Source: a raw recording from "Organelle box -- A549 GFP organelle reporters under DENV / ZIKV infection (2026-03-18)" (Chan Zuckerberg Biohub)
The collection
Live A549 human lung adenocarcinoma cells, each well carrying one GFP-tagged organelle marker, were imaged in 3D every 6 hours on a spinning-disk confocal in two uninfected wells, a Dengue-virus well and a Zika-virus well. It allows organelles and cell shape to be compared with and without infection.

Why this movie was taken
It is one of 18 uninfected control fields for this marker (wells A1 and B1), here from well A1; nobody chose it for what it shows. Left, GFP-tagged MAP4, a marker for microtubules, as the archive's maximum projection, which may not span the cells' whole depth. Right, label-free phase of the same field, one plane. There are only 4 frames, at 0, 6, 12 and 18 h after the first; 0.353 µm per pixel. Filming began a few hours after virus was added to the infected wells; this well is an uninfected control. Fluorescence is shown at gamma 0.7 with fixed contrast, and the brightest parts can saturate. Bleaching, drift and focus are uncorrected. Cells can move, divide or detach unseen between frames, and fields of one well may overlap.

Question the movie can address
Without virus, how do the microtubule signal, cell shape and cell number compare across the four time points?

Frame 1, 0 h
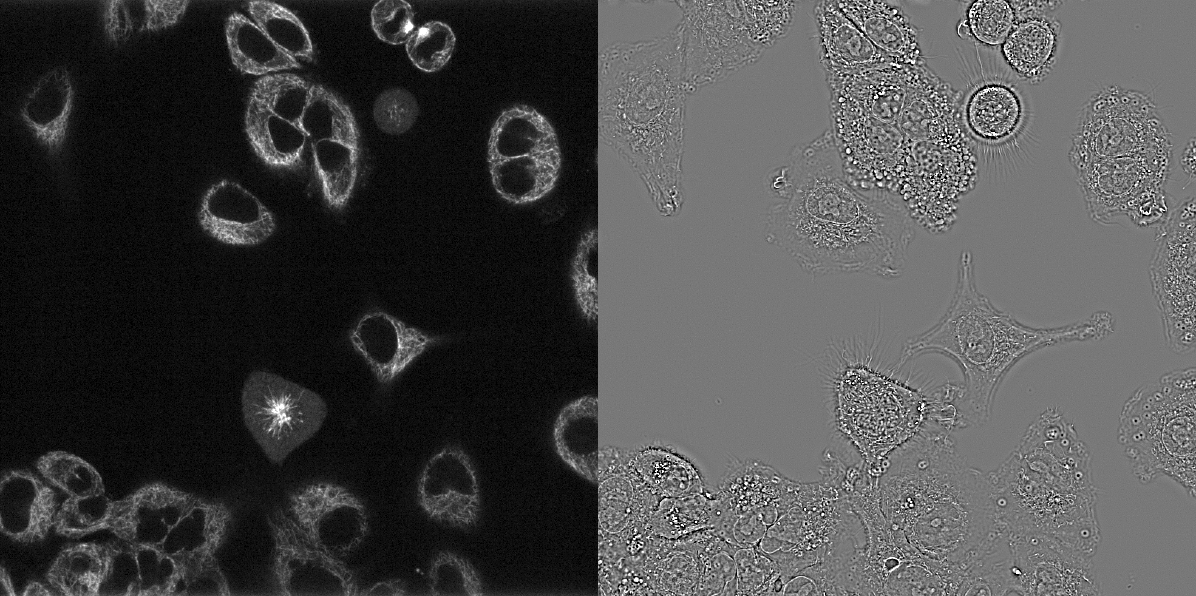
These are A549 lung adenocarcinoma cells, an epithelial line, growing as islands and scattered single cells with open substrate between them. GFP-MAP4 binds along microtubules, the dynamic tubulin polymers that shape the cell, carry and position organelles, and are rebuilt into a spindle at division. In other cells Zika gathers this network into a cage around its replication compartment (PMC8699624), so this uninfected well shows how far microtubules, shape and cell number change without virus over 18 h.

Most cells are in interphase: MAP4 decorates a dense meshwork packed around dark nuclei, which exclude it. Phase shows lamellae and long protrusions, including those of one stellate cell, reaching well beyond the MAP4 signal, perhaps because the projection misses the thin basal layer. The cells of a four-nucleus island are thick and studded with blebs, so they are not yet well spread.

The population is also proliferating. One angular cell carries a bright radial microtubule array in diffuse cytoplasmic signal, with retraction fibres around its edge, so it is probably in early mitosis or has its spindle seen end-on. A rounded cell ringed by retraction fibres holds only faint central MAP4 structure, probably a spindle mostly outside the projected depth. The diffuse signal fits the lower microtubule affinity reported for MAP4 in mitosis (PMC7479186). Two round daughters with re-formed nuclei face each other with paired MAP4 foci, one in each cell and about 6 µm apart, as expected for the two microtubule bundles flanking a midbody in late cytokinesis.

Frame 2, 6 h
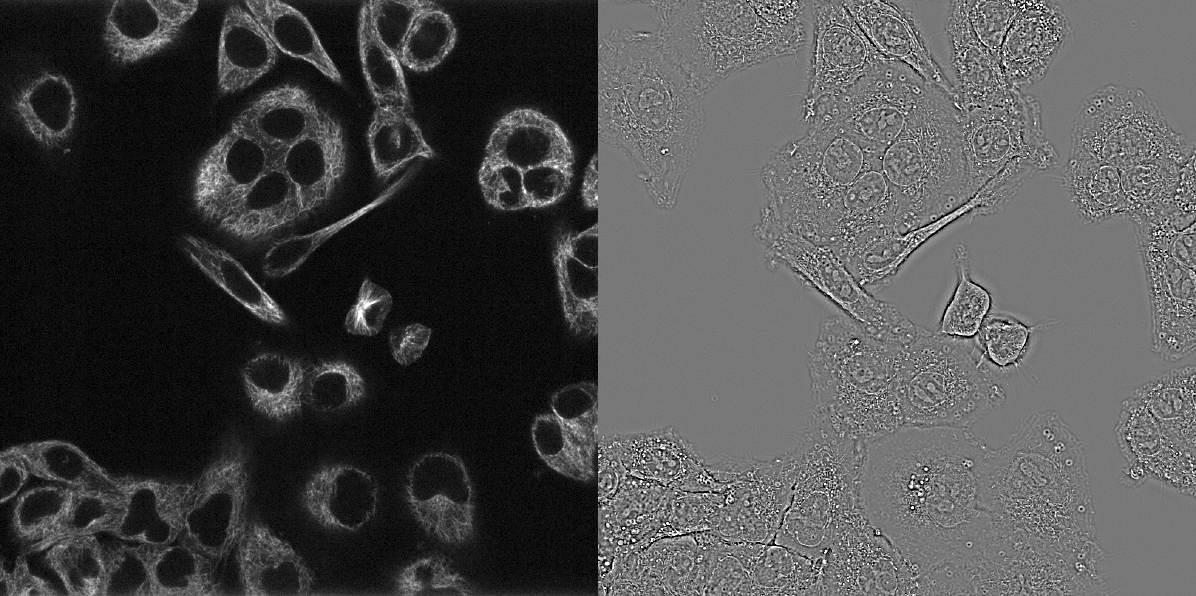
Uninfected cells keep cycling and spreading, dismantling their microtubules for division and rebuilding them afterward. Where the cell with the bright radial array stood, two neighbours now have dark nuclei and perinuclear MAP4 meshworks and have flattened into broad lamellae. They are very likely its daughters, which supports the mitotic reading. The rounded cell is also gone, probably divided into some of the nearby interphase cells. The late-cytokinesis pair has lost its bright paired foci and flattened.

The stellate cell is replaced by two small, compact cells whose microtubules radiate from bright foci. These are probably its newly separated daughters, with MAP4 loading back onto arrays as mitotic phosphorylation falls. One still bears a process ending within about 3 µm of where the stellate cell's did, as if an old attachment survived the division. In the separate two-nucleus cluster, one nucleus has given way to two side by side, each about half the area of the remaining one, so a cell there has probably divided too.

The four-nucleus island has lost its blebs and spread flat, and MAP4 no longer clearly marks boundaries between its nuclei; flattening could explain this without fusion. Beside it, two slender cells carry MAP4 bundles along their long axes, consistent with polarized, probably migratory shapes. The single cell that lay there is gone, so they may be its daughters, though six-hour gaps leave this uncertain.

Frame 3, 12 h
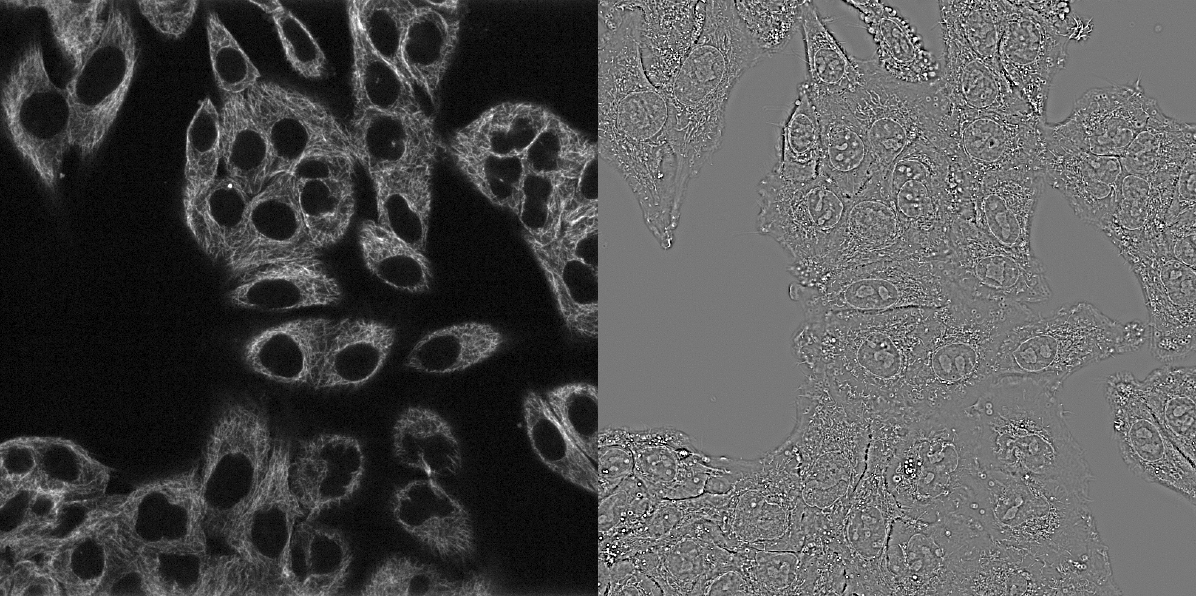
Uninfected cells are completing divisions, spreading and closing gaps, with interphase microtubules restored nearly everywhere. The two daughters of the radial-array cell remain side by side, recognisable by their position and similar nucleolar patterns, and now share a broad contact filled with MAP4 mesh. The two compact cells with bright radiating foci are gone; two tapered cells next to that pair, each with a large dark nucleus inside an even MAP4 mesh, are their most likely successors. This fits new daughters whose focused arrays gave way to a distributed network, but their identity is inferred from position alone.

Division continues: below, where one large flat cell lay, two cells with irregular nuclei now meet at a bright MAP4 focus, probably a midbody in late cytokinesis. No rounded metaphase cell is evident, but mitosis usually lasts about an hour, so most divisions fall between frames.

The slender cells have broadened or joined neighbours. The former four-nucleus island now holds about seven nuclei, through division or cells joining it, and MAP4 arcs again separate some of them, which argues against fusion. MAP4 reaches further into the lamellae: it now marks nearly half the phase-visible cell area, against about a third at 6 h, while its median brightness where visible barely changes. Spreading or a lower projected depth could do this, so it need not mean more microtubules.

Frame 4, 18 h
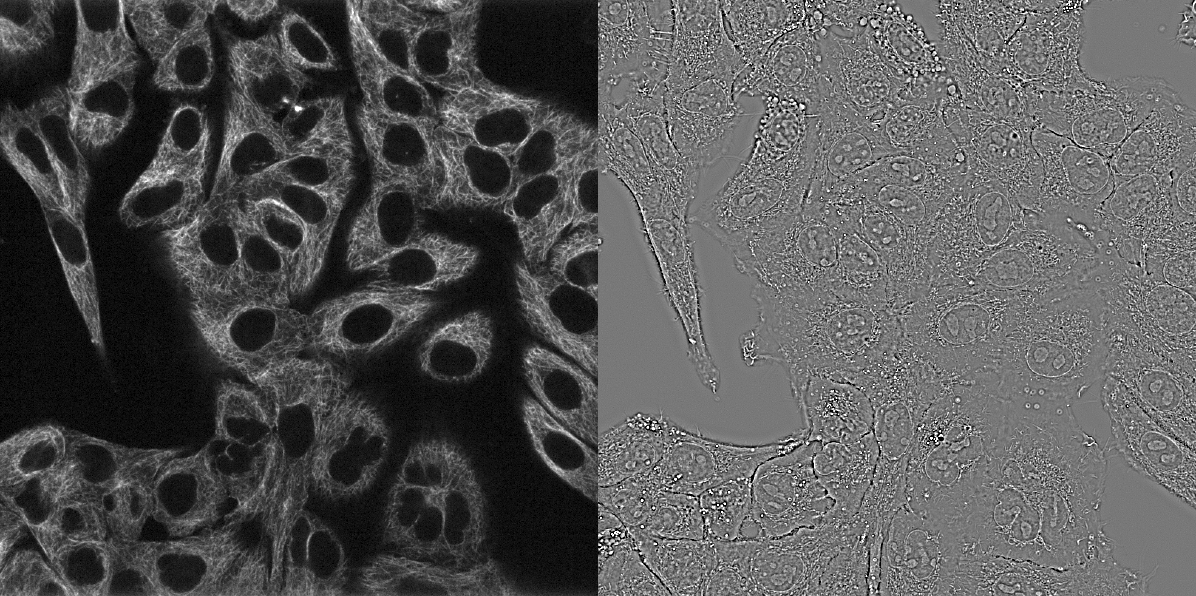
Without virus, the population keeps growing toward confluence while its interphase microtubule network stays intact. More nuclei fill the field, through division and probably some immigration. Phase shows cells over nearly nine-tenths of the field, whereas MAP4 stands clear of background over only about half. Many dark lanes between MAP4 territories are therefore covered by thin cell edges, not bare.

In the central island, two bright MAP4 foci about 5 µm apart lie between adjacent dark nuclei, nearly the spacing of the paired foci at 0 h, so they are probably the microtubule bundles flanking the midbody of a late division that began after 12 h. Lower in the island, a curved bundle hugs one nucleus, consistent with crowded cells bending their microtubules. Along the open gap, the tip of a tapered cell column has advanced about 55 µm since 12 h, roughly 9 µm per hour, with MAP4 aligned along its axis and a nucleus now inside the advancing part, as expected for polarized spreading or migration.

The earlier lower pair needs a more cautious reading: its bright focus is gone, and about five nuclear lobes now share one MAP4 mesh. The daughters may simply be pressed together, or cytokinesis may have regressed, leaving a multinucleate cell.

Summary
In A549 cells, microtubules marked by GFP-MAP4 form an interphase scaffold that is remodelled into a spindle for division and rebuilt in the daughters. At 0 h, islands and single cells sit on open substrate, most with a meshwork around a dark nucleus. One cell has a bright radial array in diffuse MAP4 signal, another is rounded with faint central structure, and one pair carries the paired foci of a probable midbody. By 6 h these have given way to flattened interphase cells, a blebbed island has spread flat, and two compact cells with radiating foci, likely new daughters, stand where the stellate cell was. By 12 h the compact cells have probably spread and acquired even meshworks, while a new pair shares a probable midbody. By 18 h cells cover most of the former open substrate, most are in interphase, and paired bright foci in the central island suggest another late division. The lower microtubule affinity of mitotic MAP4 is known from other work (PMC7479186) and was not measured here.

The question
The movie answers partly. The interphase MAP4 network persists in all four frames; brief exceptions are mitotic or newly divided cells at 0 and 6 h and probable midbodies at 0, 12 and 18 h. Shape shifts from scattered, sometimes stellate or blebbed cells (0 h) through slender and compact forms (6 h) to broad contacting cells (12 and 18 h). Nuclei number about 30, 40, 48 and 55, give or take five, through division and probably some immigration. Cells seen in phase cover about 57, 65, 76 and 89% of the field, and clear MAP4 signal about 17, 23, 36 and 48%. Median MAP4 brightness where it is visible rises only slightly and saturation is negligible, so the gain is mainly in area; spreading or projected depth could produce it, and it cannot be read as more polymer per cell. Two other uninfected fields, one in a second well, also gain both kinds of coverage, though they start sparser and end less covered. One field cannot give a reliable growth rate or a virus effect.

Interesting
1. The large flat cell beside the lower sheet apparently divides by 12 h, yet about five nuclear lobes share one MAP4 mesh at 18 h. Cytokinesis may have regressed, or daughters may overlap. Confidence is low to moderate; image every 5–10 minutes with membrane and DNA markers.

2. At 6 h one compact daughter bears a process ending within about 3 µm of where the stellate mother's ended at 0 h. Daughters are known to respread along retraction fibres into the mother's footprint, and activated Ras can sever those fibres (PMC7614879); A549 carries KRAS G12S (PMC10001819), so a surviving attachment would show that some shape memory remains. Confidence is moderate to low, because the process could have regrown; track it through mitosis with adhesion and membrane markers.

3. At 0 h the cell with the radial array is angular, whereas another mitotic cell is fully round. It may be in early mitosis, or adhesion may limit its rounding. In another uninfected well, cells with what look like bipolar spindles are also oval or tapered, so incomplete rounding is probably not confined to early mitosis. Confidence is moderate for mitosis and low for the cause; combine a DNA dye with rapid 3D imaging, then perturb adhesion.

